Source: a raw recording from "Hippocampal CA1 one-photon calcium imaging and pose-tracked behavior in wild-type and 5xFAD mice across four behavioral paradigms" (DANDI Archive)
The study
The authors imaged dorsal CA1 through a GRIN lens with a head-mounted miniscope in freely moving mice, in three kinds of open field and a contextual fear task, to ask how cells represent place, movement, objects and context across days, genotypes and treatments (saline or MK-801).

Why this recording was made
It is one of 201 sessions, not chosen for what it shows. Wild-type female F41, 11 months old, is on her first exposure to the fear-conditioning chamber, a week before any shock or injection in this task. GCaMP6s (AAV, CAG promoter) brightens as calcium rises in active neurons. Left: fluorescence, fixed contrast. Right: local dF/F above each pixel's 30th percentile, diffuse background removed, black 0 to white +21.5%; field-wide changes show only on the left. Clip 0-59.43 s, starting 41 s into the session; 178 frames, each averaging 10 raw frames (about 0.34 s apart), so faster events are blurred. Rigid motion correction; bleaching uncorrected. Pixels 2.5 µm; each panel about 960 µm wide. The animal is not shown. Scored body motion (arbitrary units) is highest at 8-12 s and lowest at 40-42 s; no freezing bouts of 1 s or more.

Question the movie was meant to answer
Which parts of the field change in calcium signal, when, and is there any relation to the mouse's movement?

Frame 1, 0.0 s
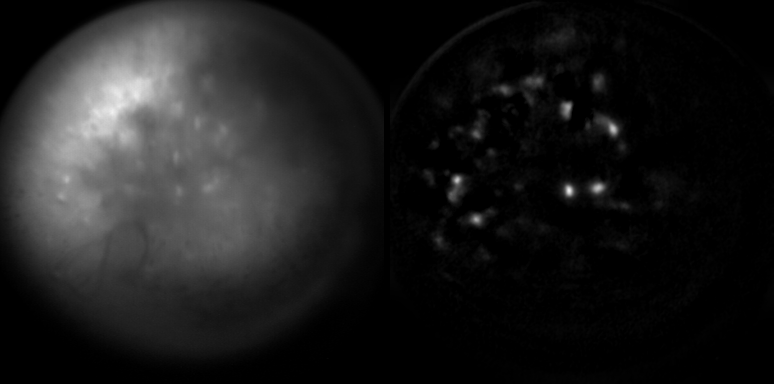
This is dorsal CA1, where pyramidal cell bodies sit in a thin layer and receive CA3 and entorhinal input. When such a cell fires a burst, calcium enters through voltage-gated channels and binds GCaMP6s, which brightens quickly and fades over about a second or more, so each glow reports recent spiking rather than single spikes. In other work only a small fraction of CA1 cells is active at any place, and running and novelty shift which cells fire and how strongly. F41 is meeting this chamber for the first time, unshocked, so the recording can ask which cells rise, when, and whether they follow her movement.

At the start, activity is sparse and scattered: two compact, soma-sized cells near the middle, another beside a fainter curved patch, and several toward the brighter flank stand above their own baselines, while most of the field is quiet. Their different brightnesses probably reflect different burst sizes, times since firing, or depths. The CAG promoter is not restricted to pyramidal cells, so some could be interneurons, and the hazier patches may be deeper cells or neuropil. The broad unevenness in raw fluorescence probably reflects expression, focus and depth, not activity; the dark loop is probably a blood vessel absorbing light.

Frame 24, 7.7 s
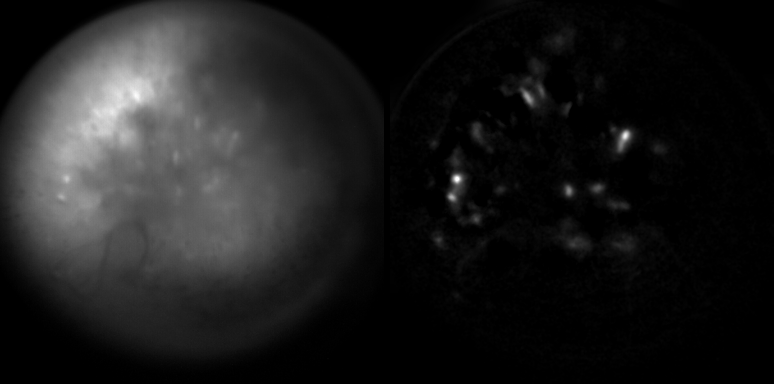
Activity passes between small groups of CA1 cells rather than rising across the field. Next to the cell by the curved patch, a neighbour begins to glow by 1.3 s and is brightest at about 2.7-4.0 s, while the first cell dims. By 7.7 s the neighbour's glow has weakened and stretched to one side, probably because an adjoining cell or a process has joined in. Near the bright flank, an elongated cell rises by 4.0 s, peaks around 5.0-6.4 s, then starts to fade.

The two middle cells dim gradually over nearly 8 s, slower than a single GCaMP6s transient, so they probably kept firing at a falling rate; bleaching could add to the decline. One flank cell stays bright throughout. Hazy patches below the middle pair, one at 5.0 s and a second by 6.4 s, are probably out-of-focus cells or neuropil.

Such turnover would fit cells tuned to changing position or experience, but her position is not shown. These rises precede her most vigorous movement at 8-12 s, so they do not yet show a link.

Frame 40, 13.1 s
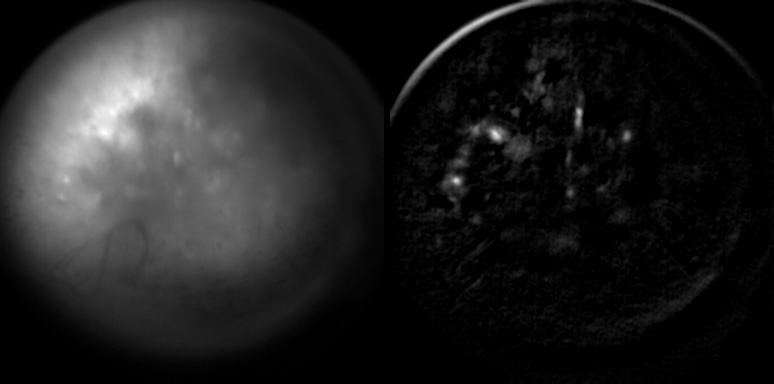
As F41 moves most vigorously, CA1 activity redistributes rather than rising together. An elongated cell between the bright flank and the neighbour that flared earlier switches on between 8.1 and 9.1 s and stays active, dimming slowly. The hazier group beside the flank's fading elongated cell strengthens around 10.4-11.4 s, as does a curved band farther along the flank. A compact cell appears beside the earlier neighbour by 11.1 s and is nearly lost by 13.1 s. Meanwhile the middle pair and the hazy patches below them weaken.

Opposite changes during the same movement, with field-wide raw fluorescence within about 2% of baseline, argue against one movement-driven gain across all cells. Running probably increases drive to CA1, while position and inhibition decide which cells fire, but these frames cannot separate them.

As movement subsides, the whole field begins to brighten at 12.8 s and is about 6% above baseline by 13.1 s, probably from many deeper cells and neuropil gaining calcium. The tissue shifts at the same moment, shown by the rim arc, so finer changes are less certain, but the bright spot in the curved band also rises steeply in raw fluorescence.

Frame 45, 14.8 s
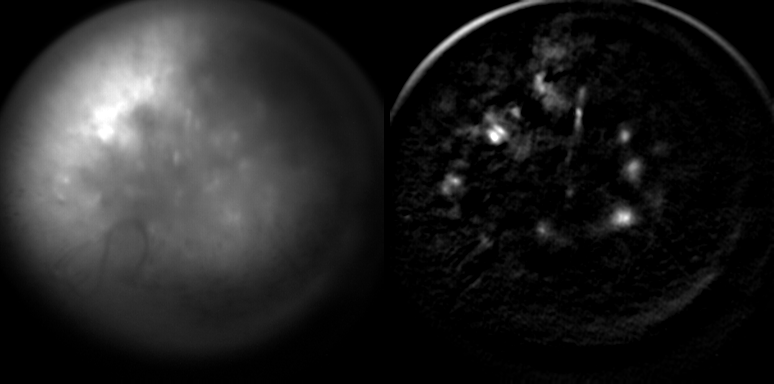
Calcium rises across the whole CA1 field, with a new set of cells standing out above it, after F41's most vigorous movement has passed. Raw fluorescence climbs from about 6% above baseline at 13.1 s to 11% at 14.8 s, most strongly along the flank. Many deeper cells and neuropil probably gain calcium together, although the tissue is displaced throughout and may contribute.

On the side of the field away from the bright flank, one cell is barely above baseline at 13.1 s, climbs within about a second and levels off near 14.4 s. That fits a burst followed by GCaMP6s's slow decay, or by continued firing. Between it and a compact cell that was already active, a hazier source appears by 13.4 s and sharpens at 14.8 s, perhaps as an adjoining cell joins.

On the flank, the bright spot at the near end of the curved band shows two close lobes by 13.4 s, probably neighbouring cells. These rises continue while the rim arc fades and returns, so calcium explains them better than tissue shift alone. The patch farther along the flank strengthens as the arc returns, so it is less certain.

Scored movement falls from about 715 at 8-12 s to 274 at 12-14 s and 135 at 14-16 s, so the shared rise comes as she slows. A new position or lingering arousal could also explain it.

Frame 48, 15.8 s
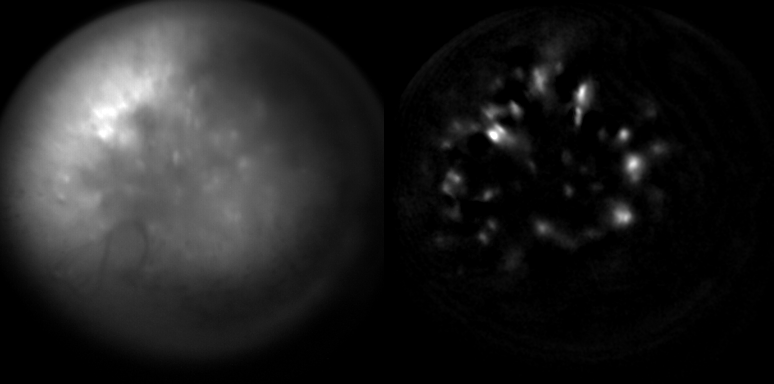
CA1's shared calcium rise passes its peak while individual cells keep stepping up. Field-wide raw fluorescence falls from about 11% above baseline at 14.8 s to 7.5% by 15.8 s. Against that fall, a compact source beside the elongated cell, at its end nearer the rim, is faint at 14.8 s, brightens through 15.1 and 15.4 s, and outshines the original by 15.8 s. This gradual rise beside a fairly steady neighbour fits a separate cell firing a burst that fills GCaMP6s with calcium, although a brightening part of the same cell is possible.

Many other small spots around the field and beside the flank appear together at 15.1 s, just as the rim arc largely vanishes, then barely change. That synchrony probably reflects tissue returning to register or focus, exposing cells that joined during the rise, rather than a fresh population burst. The source across the field that sharpened earlier also brightens at 15.1 s, so its gain is ambiguous.

The field stays bright after the tissue has settled back, so displacement cannot explain the whole shared rise; its slow fall fits GCaMP6s shedding calcium. Movement is low over 14-16 s, about 135 against 715 at 8-12 s, but one such pairing could be chance.

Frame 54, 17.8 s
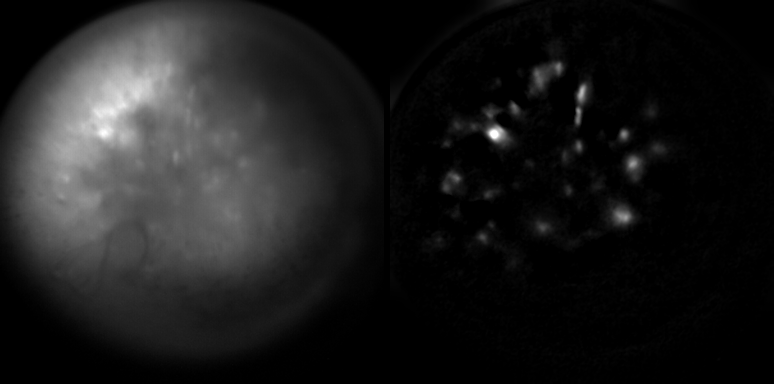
CA1's shared rise drains away while firing keeps passing from cell to cell. Field-wide raw fluorescence falls from 7.5% above baseline at 15.8 s to baseline by 17.5 s, as expected when many sources stop firing and GCaMP6s sheds calcium.

On the flank, the nearer of the two close lobes keeps brightening in raw fluorescence until about 17.5 s while its partner sinks into its shoulder by 16.5 s. This supports two cells, one still firing and the other decaying.

The compact source that had overtaken the elongated cell peaks near 16.1 s and then dims by about a third, while the elongated cell beside it fades more slowly and shows two segments. Their separate time courses support two cells. Just beyond them, a compact source and a hazier companion appear together between 16.5 and 16.8 s, then weaken by 17.8 s, the haze more completely. That fits a short burst with nearby neuropil or a deeper cell. On the far flank, a small spot beside a hazy patch brightens at 17.5 s, but edge shifts at 17.1-17.8 s make this less certain.

Across the field, the bright cell that climbed after 13 s dims slowly. Scored movement recovers to 464 at 16-18 s as the shared signal falls, the opposite of a simple movement-driven gain.

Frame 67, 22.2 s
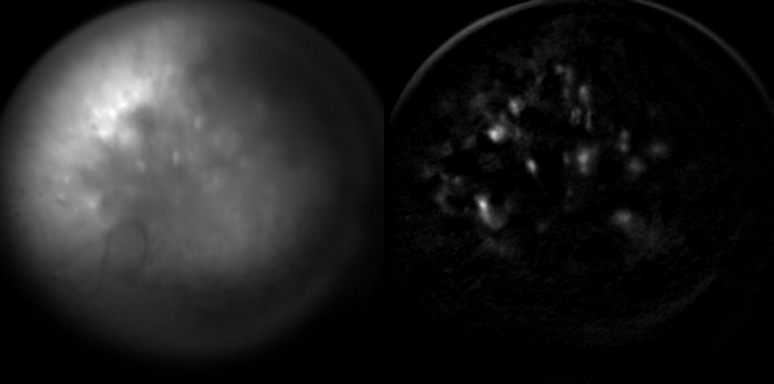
CA1 lets older activity decay, then recruits new cells. The source beside the elongated cell and the bright cell across the field keep dimming, while the compact flank cell stays near the display ceiling to about 19.5 s before it fades. Nearer the rim from it, a smaller flank cell roughly doubles its signal at 18.5-18.8 s. At 19.8 s two lobes light up beside the elongated cell, where its thin extension had been. They could be neighbouring cells; the rim arc is faint then, so refocusing is a weaker explanation.

The clearest new burst comes from a compact cell between the flank and the middle. It is barely detectable at 20.1 s, bright by 20.5 s and fading through 22.2 s, a fast rise and slower decay typical of GCaMP6s. From 21.5 s a cell beside the vessel loop brightens at the end of a curved, hazier tail, perhaps a process or a deeper neighbour, and by 22.2 s a diffuse source appears near the middle. Both coincide with a strengthening arc and are less certain.

Field-wide fluorescence is near baseline to 20.1 s and about 5% up by 22.2 s. Scored movement is moderate over 18-22 s (300, then 267), so these single-cell bursts do not need a large movement change.

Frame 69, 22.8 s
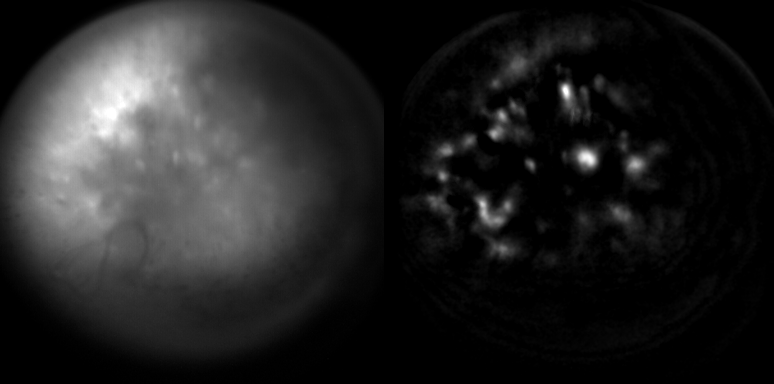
CA1 brightens across the whole field as several separated cells fire together, a far more coordinated rise than the earlier cell-by-cell turnover. Raw fluorescence climbs from about 5% above baseline at 22.2 s to 14% at 22.8 s in every region. Shared input probably raises calcium in deeper cells and neuropil as well as in the sharp sources.

The diffuse middle source, doubtful at 22.2 s, becomes a strong glow by 22.5 s and brightens again by 22.8 s. An elongated cell nearer the rim follows the same course. Beside the vessel loop, the curved tail gains a second arm, making a U, probably a cluster of neighbouring cells or neuropil rather than one process. The broad flank band and a stronger cell across the field stand out at 22.8 s.

All these gains continue as the rim arc weakens, so calcium entry explains them better than refocusing. The compact cell that burst at 20.5 s keeps fading, so the shared rise is not equal in every cell.

Scored movement averages only 95 over 22-24 s. A sharp-wave ripple train during a pause could supply such input, but ripples are not measured. In other work on novel exploration, CA1 pyramidal cells fired faster during immobility and also synchronised outside ripples (PMC12517686), so stillness need not mean ripples.

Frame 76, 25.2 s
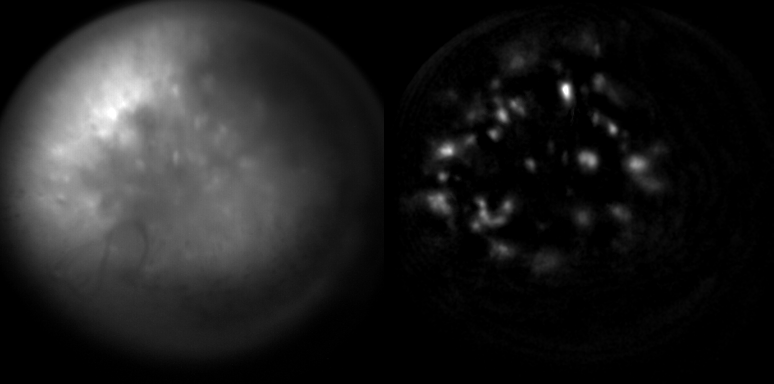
CA1's shared rise peaks and drains while the recruited cells diverge. Field-wide raw fluorescence reaches about 18% above baseline at 23.2 s, then falls by half within two seconds, to 7% at 25.2 s. That slow fall fits many cells and much neuropil shedding calcium together, and it happens with the tissue settled back in place.

The middle source is dimming by 23.5 s and loses half its signal by 25.2 s, as expected when a burst ends. As it fades it shows two lobes, so it is probably two touching cells. The elongated cell nearer the rim instead brightens to about 23.5 s and is still intense at 25.2 s, probably because it keeps firing. Shared input may have started them together, but it did not set how long each stayed active.

Recruitment continues meanwhile: a short row of compact cells between the elongated cell and the bright cell across the field emerges at 23.2 s, is distinct by 23.5 s and then lasts. A hazy patch in the lower middle rises similarly, probably deeper cells or neuropil. The U dims while a lobe forms beside its base, favouring a cluster of cells. The broad flank band persists after the rim arc has gone and fades with the shared signal, so calcium is the likelier source.

Scored movement is 95 at 22-24 s and 232 at 24-26 s, so the signal peaks in a quiet moment.

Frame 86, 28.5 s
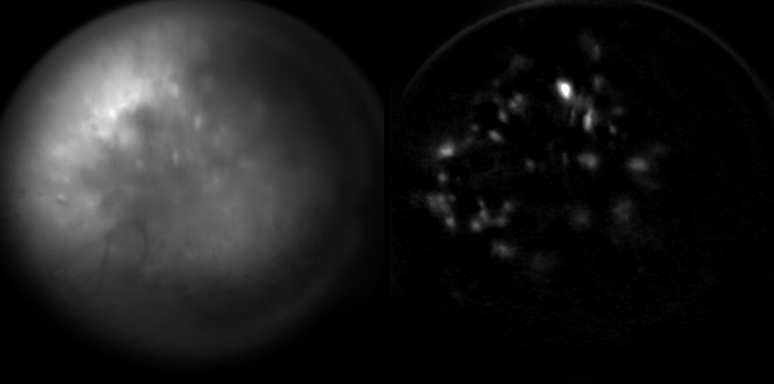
CA1 mostly winds down here, then a new cell joins. Field-wide fluorescence returns from about 7% above baseline to near baseline. Through 26.9 s the row of compact cells, the U cluster, the bright cell across the field and the two-lobed middle source dim with little change in position, as expected if firing has slowed and GCaMP6s is shedding calcium.

From 27.5 s an elongated cell lights up beside the fading end of the row nearest the intense elongated cell, faint and ring-like at first, then bright and solid by 28.5 s. Its rise over about a second, also visible in raw fluorescence, fits a burst. The early ring could be cytoplasmic GCaMP6s around a nucleus, but the rim arc returns at the same time, so a small tissue shift may have shaped it. The intense cell, which had dipped, brightens again from 27.9 s and broadens by 28.5 s, with haze toward the new cell, probably neuropil or deeper neighbours.

The rise continues as the arc weakens, favouring calcium, while distant cells keep fading, arguing against a general gain. Scored movement stays moderate (232, 302 and 228 in the 2-s averages from 24 to 30 s), so nothing in it marks this local burst.

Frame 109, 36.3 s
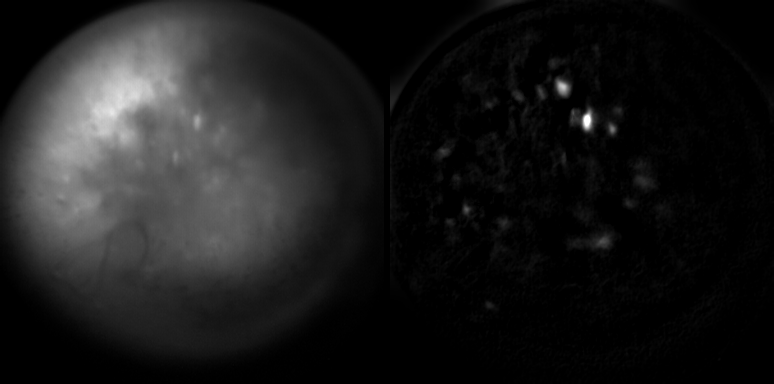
Firing passes between adjacent CA1 cells here while much of the earlier group keeps decaying. The intense elongated cell stays at the display ceiling with a raw peak near 30 s, then dims slowly to 36.3 s, probably as its firing slows. A thin cell beside the elongated one recruited at 27.5 s lights up at 28.9 s, where a lobe glowed at 19.8 s, and already outshines it by 29.2 s; it steps up again at 30.6 s. The recruited cell then surges between 32.2 and 33.6 s, clearly in raw fluorescence too, and stays bright: probably a second, stronger burst followed by continued firing. Its thin neighbour becomes broader and two-lobed, then fades, perhaps because another cell or out-of-focus neuropil joined in.

Across the field, the bright cell fades as a hazier patch beside it rises and then weakens. A deeper-looking source in the lower middle strengthens by 32.2-34.9 s. The U cluster and flank dim, although tissue shift at 31.2 and 36.3 s blurs their small spots.

These opposite changes argue against one common drive. Scored movement drops to 120 at 30-32 s and 134 at 34-36 s, yet field-wide fluorescence only sags, to about 4% below baseline. Low movement alone therefore does not trigger a shared rise.

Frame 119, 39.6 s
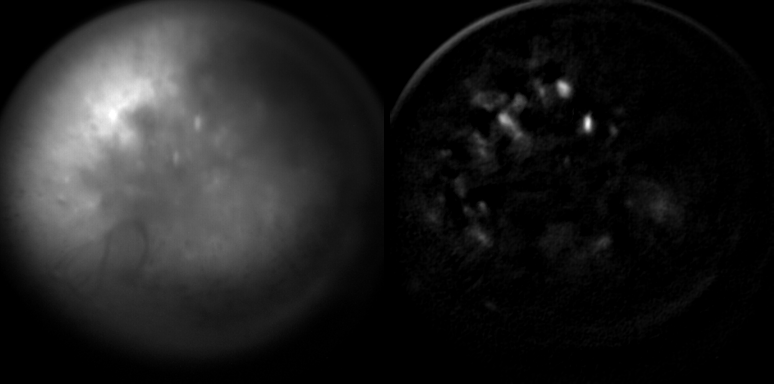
CA1 begins another field-wide rise as F41 approaches her stillest period. Raw fluorescence climbs from about 3% below baseline at 36.3 s to 4% above it at 39.6 s, in the lower and far field as well as the flank, so many deeper cells and neuropil probably gain calcium together.

Local changes sit on top of it. Beside the intense elongated cell, a thin neighbour brightens by 36.9 s, dips, then merges into a brighter haze around 38.9 s and weakens by 39.6 s, fitting brief bursts with nearby neuropil. The cluster near the vessel loop strengthens until about 38.3 s, before the rim arc returns, so calcium is the likelier cause. From 37.9 s, hazy patches emerge along the flank; by 38.6 s they include a slanted band that intensifies through 39.6 s. Its breadth and blur suggest overlapping deeper cells or neuropil receiving shared input, though refocusing could inflate its later growth as the arc strengthens.

The recruited elongated cell and the lower-middle source meanwhile dim, so the shared rise is not equal in every cell. Movement is still moderate here (344 at 36-38 s, 373 at 38-40 s), so the rise starts before she becomes still. Approaching the end of a movement bout, or a new position, fits as well as stillness itself.

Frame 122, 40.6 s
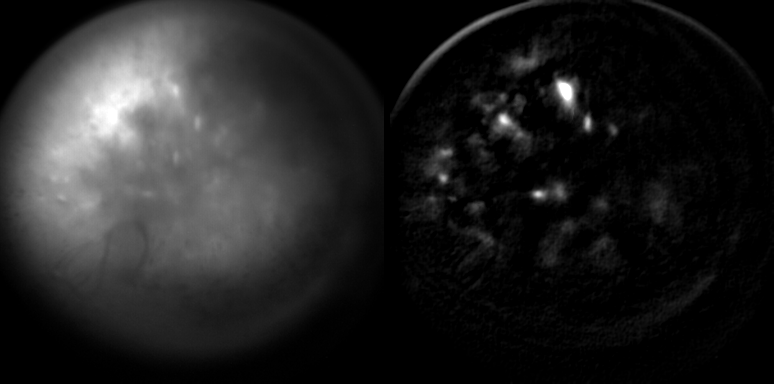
CA1's shared rise steepens and one cell fires a strong new burst as F41 enters her stillest period. Field-wide raw fluorescence goes from about 4% above baseline at 39.6 s to nearly 12% at 40.6 s. On top of it the intense elongated cell, still modest at 39.6 s, climbs steeply through 40.6 s and saturates the dF/F display, with a matching glow in raw fluorescence. It is probably firing a fresh, stronger burst on top of leftover GCaMP6s signal; its fuzzy skirt is probably scattered light or nearby neuropil. Meanwhile the recruited elongated cell beyond it keeps dimming.

Between the flank and the middle, a compact cell barely detectable at 39.6 s appears by 40.0 s and is bright by 40.3 s, while a hazier companion lags and strengthens to 40.6 s, probably a deeper neighbour. Two small flank spots also rise, but the rim arc strengthens throughout, so refocusing could contribute there. The slanted band keeps a bright core.

Scored movement drops from 373 at 38-40 s to 75 at 40-42 s, so the steepest part of the rise matches the fall in movement. Synchronous ripple input is possible, but ripples are not measured, and the dimming cell shows that the drive does not reach every cell equally.

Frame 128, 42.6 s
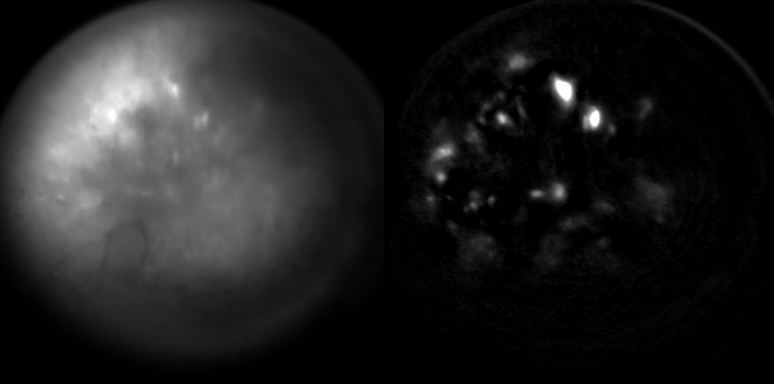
CA1's shared rise crests in F41's stillest two seconds, while firing passes between close neighbours. Field-wide raw fluorescence peaks at about 14% above baseline at 41.6-42.0 s, then drops to about 6% by 42.6 s, probably as many cells and neuropil stop gaining calcium and GCaMP6s releases it.

Beside the dimming elongated cell recruited at 27.5 s, on the side away from the intense one, a second lobe appears at 41.3 s, outshines it by 41.6 s and nears display saturation from 42.0 s. Its centre lies about 20 µm from the dimming cell and raw fluorescence shows two streaks, so a different neighbouring cell is probably bursting. The intense cell keeps brightening in raw fluorescence to about 42 s behind the display ceiling, so its burst is still building; its skirt spreads until 41.6 s and then shrinks.

Between the flank and the middle, the compact cell fades from 41.0 s as its companion strengthens and overtakes it by 41.3 s. The slanted band loses its haze as the rim arc weakens, so refocusing probably inflated it.

Stillness does not silence CA1 here: the shared signal crests at the lowest movement (75) and falls while movement is still low (107 at 42-44 s). It is therefore a transient, not a level that tracks movement, and rises beside declines show it is uneven.

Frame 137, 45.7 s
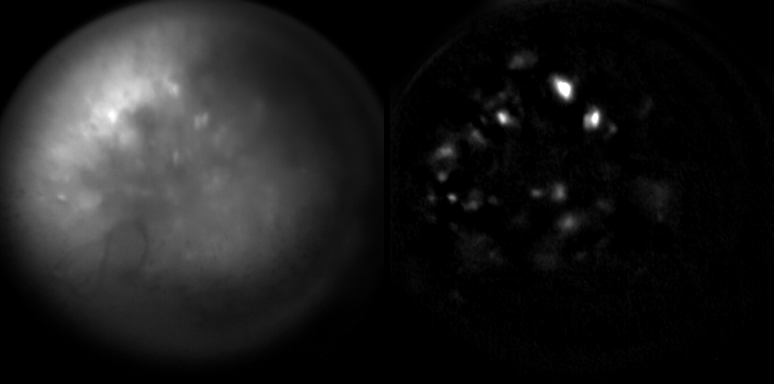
CA1 lets its recent bursts and its shared rise decay while recruiting two weaker sources. Field-wide fluorescence falls from about 6% above baseline to near baseline by 43.6 s. The intense cell and its bursting neighbour stay at or near the display ceiling, but both dim in raw fluorescence, the intense cell by about a third, as firing slows and GCaMP6s sheds calcium. The older lobe beside that neighbour persists as a dimmer, separate source, supporting two cells. The compact cell and its companion between flank and middle, and the haze across the field, also fade, while the compact core of the slanted band brightens again at 43.0-43.6 s.

Below that fading pair, a hazy source emerges by 44.3 s, strengthens by 44.7 s and lasts to 45.7 s, probably a deeper cell or local neuropil. Between the flank and the cluster near the vessel loop, a compact spot appears at 44.3 s and sharpens by 45.0 s, fitting a small burst.

The cluster's sharp spots blur as the rim arc disappears, so some of their earlier detail probably came from tissue shift. Movement rises from 107 at 42-44 s to 239 at 44-46 s as these two weak sources appear, but the shared signal does not follow it.

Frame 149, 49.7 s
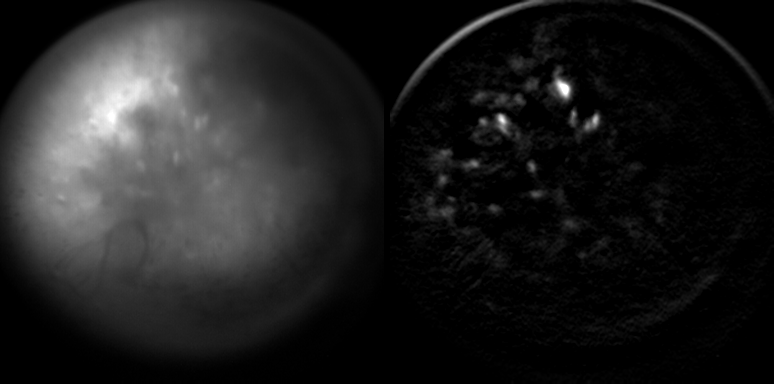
CA1 recruits small neighbours around its recent bursters as those bursts wind down. From 46.3 s the intense elongated cell gains a lobe on its rim side, which then thins, fitting a brief burst in an adjoining cell. A compact source nearer the flank also brightens at 46.0-46.7 s with a hazy extension; the haze fades sooner, so it is probably nearby neuropil or a deeper cell.

From 47.0 s the bright core of the flank's slanted band develops a faint streak toward the middle, perhaps a dendrite or deeper cells. At 47.3 s the compact cell between flank and middle doubles its signal and again outshines its fading companion, a second small burst, while a slender source lights up just above it where a cell burst at 20.5 s, so it is probably the same cell. Both rise while the rim arc is weak, favouring calcium over refocusing.

The bursting neighbour dims by 49.7 s, leaving its two lobes more alike. A thin source beside it appears at 49.0 s, where one fired at 28.9 s, so it is probably that cell again, though the arc returns soon after. The field-wide texture and sharper losses at 49.7 s are less certain.

Scored movement is 176 at 46-48 s and 445 at 48-50 s. Field-wide fluorescence starts up late in that second bout, about 5% above baseline by 49.7 s.

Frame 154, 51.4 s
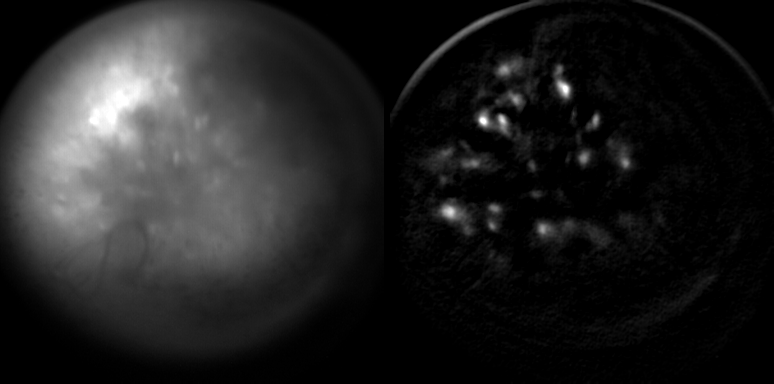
CA1 recruits cells across much of the field within about 1.4 s, on top of another field-wide rise. Raw fluorescence climbs from about 5% above baseline at 49.7 s to 11% at 51.4 s, so deeper cells and neuropil probably gain calcium along with the sharp sources.

The order is staggered. Sources near the vessel loop and in the lower middle begin faintly at 50.0 s and are strong by 50.7 s. Beside the streaked core of the flank's slanted band, a compact cell climbs until it outshines it by 51.4 s, while hazier patches strengthen toward the rim. At 51.0 s the middle source that fired at 22.5 s reappears weakly, and at 51.4 s another cell sharpens across the field.

The step at 50.4 s coincides with a weaker rim arc, so refocusing may have helped reveal it, but most sources persist as the arc returns, favouring calcium. The hazy lower band is less certain.

The bursting pair dims meanwhile, so shared input reaches cells selectively. Scored movement drops from 445 at 48-50 s to 106 at 50-52 s as the signal crests, as happened at 14-16, 22-24 and 40-42 s. That repetition makes a link with slowing more plausible, whether through a pause, a ripple train, arousal or a new position, but the field stayed dim in other quiet spells.

